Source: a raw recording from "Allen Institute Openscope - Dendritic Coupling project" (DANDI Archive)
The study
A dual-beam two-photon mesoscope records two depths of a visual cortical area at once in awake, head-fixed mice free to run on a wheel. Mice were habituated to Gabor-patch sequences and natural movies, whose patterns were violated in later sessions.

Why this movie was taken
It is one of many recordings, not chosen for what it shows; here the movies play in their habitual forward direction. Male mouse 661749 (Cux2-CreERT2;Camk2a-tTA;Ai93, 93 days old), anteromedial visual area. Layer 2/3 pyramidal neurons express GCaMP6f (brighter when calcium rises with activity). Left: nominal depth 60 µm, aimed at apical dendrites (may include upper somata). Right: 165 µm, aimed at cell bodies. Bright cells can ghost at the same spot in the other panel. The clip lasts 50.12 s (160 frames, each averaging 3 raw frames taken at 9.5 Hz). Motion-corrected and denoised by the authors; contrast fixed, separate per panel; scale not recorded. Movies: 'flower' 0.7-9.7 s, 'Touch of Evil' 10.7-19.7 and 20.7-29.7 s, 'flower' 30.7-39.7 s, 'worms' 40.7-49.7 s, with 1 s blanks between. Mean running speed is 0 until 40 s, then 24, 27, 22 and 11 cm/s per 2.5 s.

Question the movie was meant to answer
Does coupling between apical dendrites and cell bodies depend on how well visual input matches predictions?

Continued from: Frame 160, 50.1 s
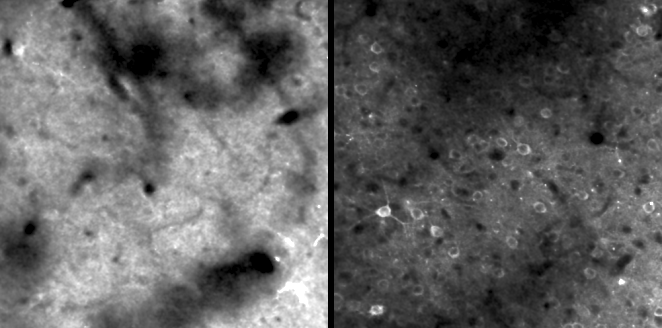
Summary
Layer 2/3 pyramidal neurons receive largely local and feedforward input near the soma and more long-range feedback in apical tufts; spikes and dendritic calcium events can link the two. Here GCaMP6f reported sparse firing, much of it repeatable. Fine deep processes and a small source brightened within 0.7 s of both "Touch of Evil" starts (11.0–11.3 and 21.1–21.4 s), some again, more weakly, at the "worms" start, but not at "flower". Other neurons then fired at similar moments in both runs (13.2 and 22.7 s; 13.9 and 24.3 s). A different group rose about 1.2 s into both "flower" runs (1.9 and 31.8 s). One neuron near the lower edge fired just after all five movie ends, and occasionally otherwise. The brightest neuron was not locked to the movies: it rose at 8.5 s and more slowly to 20.8 s, across a blank. After running began at 40 s the somata showed no abrupt common rise, but several fired strongly and the diffuse signal of both planes was about 5% higher near 46 s. A similar but briefer diffuse rise came at 13.2 s without running.

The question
The movie does not answer it. All clips ran in their habitual direction, so there is no violation to compare with, and running overlaps "worms". Coupling itself is also unmeasured, because no tuft was traced to its soma. In layer 5 of primary visual cortex, tuft, trunk and soma are highly coupled (PMC6974354), but that need not hold here. Shallow spots over active somata (8.8, 20.8 and 45.7–47.0 s) are probably ghosts. Puncta without a matching soma (37.8 s) have unknown parents, so they do not demonstrate uncoupled dendrites. Two pairings are worth following. A shallow spot rose with a deep soma some distance to its side at 20.5 and again at 26.5 s, though other cells were active too. At 50.1 s branching shallow processes rose with a compact deep spot too bright to be their ghost, perhaps one cell's tuft and trunk.

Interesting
First, the deep plane carried scene timing. Across all deep sites, the two "Touch of Evil" runs correlated at 0.37 when aligned and about 0.02 when misaligned, and still above chance from 2 s onward; "flower" repeated more weakly (0.18), mainly near its start. Shallow sites away from ghosts also repeated for "Touch of Evil" (0.14). Another recording of this mouse repeated for that movie too (0.42), but not for "flower". Most fine processes responded equally both times, so there is no general adaptation. I am confident of the repeat. Many randomized repeats, with eye tracking and axon-only labelling, would show what drives it and whether the processes are dendrites or axons.

Second, one neuron fired after five of five offsets, and a beaded shallow process brightened after the last three, faintly at the end. I am confident of the neuron's timing and less so of the process. They could signal luminance decrease or the end of a familiar sequence; omitting or shortening the blank, or ending clips early, would separate these.

Third, the shallow branches at 50.1 s brightened together just after an offset, as a widespread tuft event would; an axonal arbor is less likely given the broad junction. I am moderately sure it is dendritic. Sparse labelling with a volume stack would identify the parent, and faster imaging of trunk and tuft would show where calcium rises first.

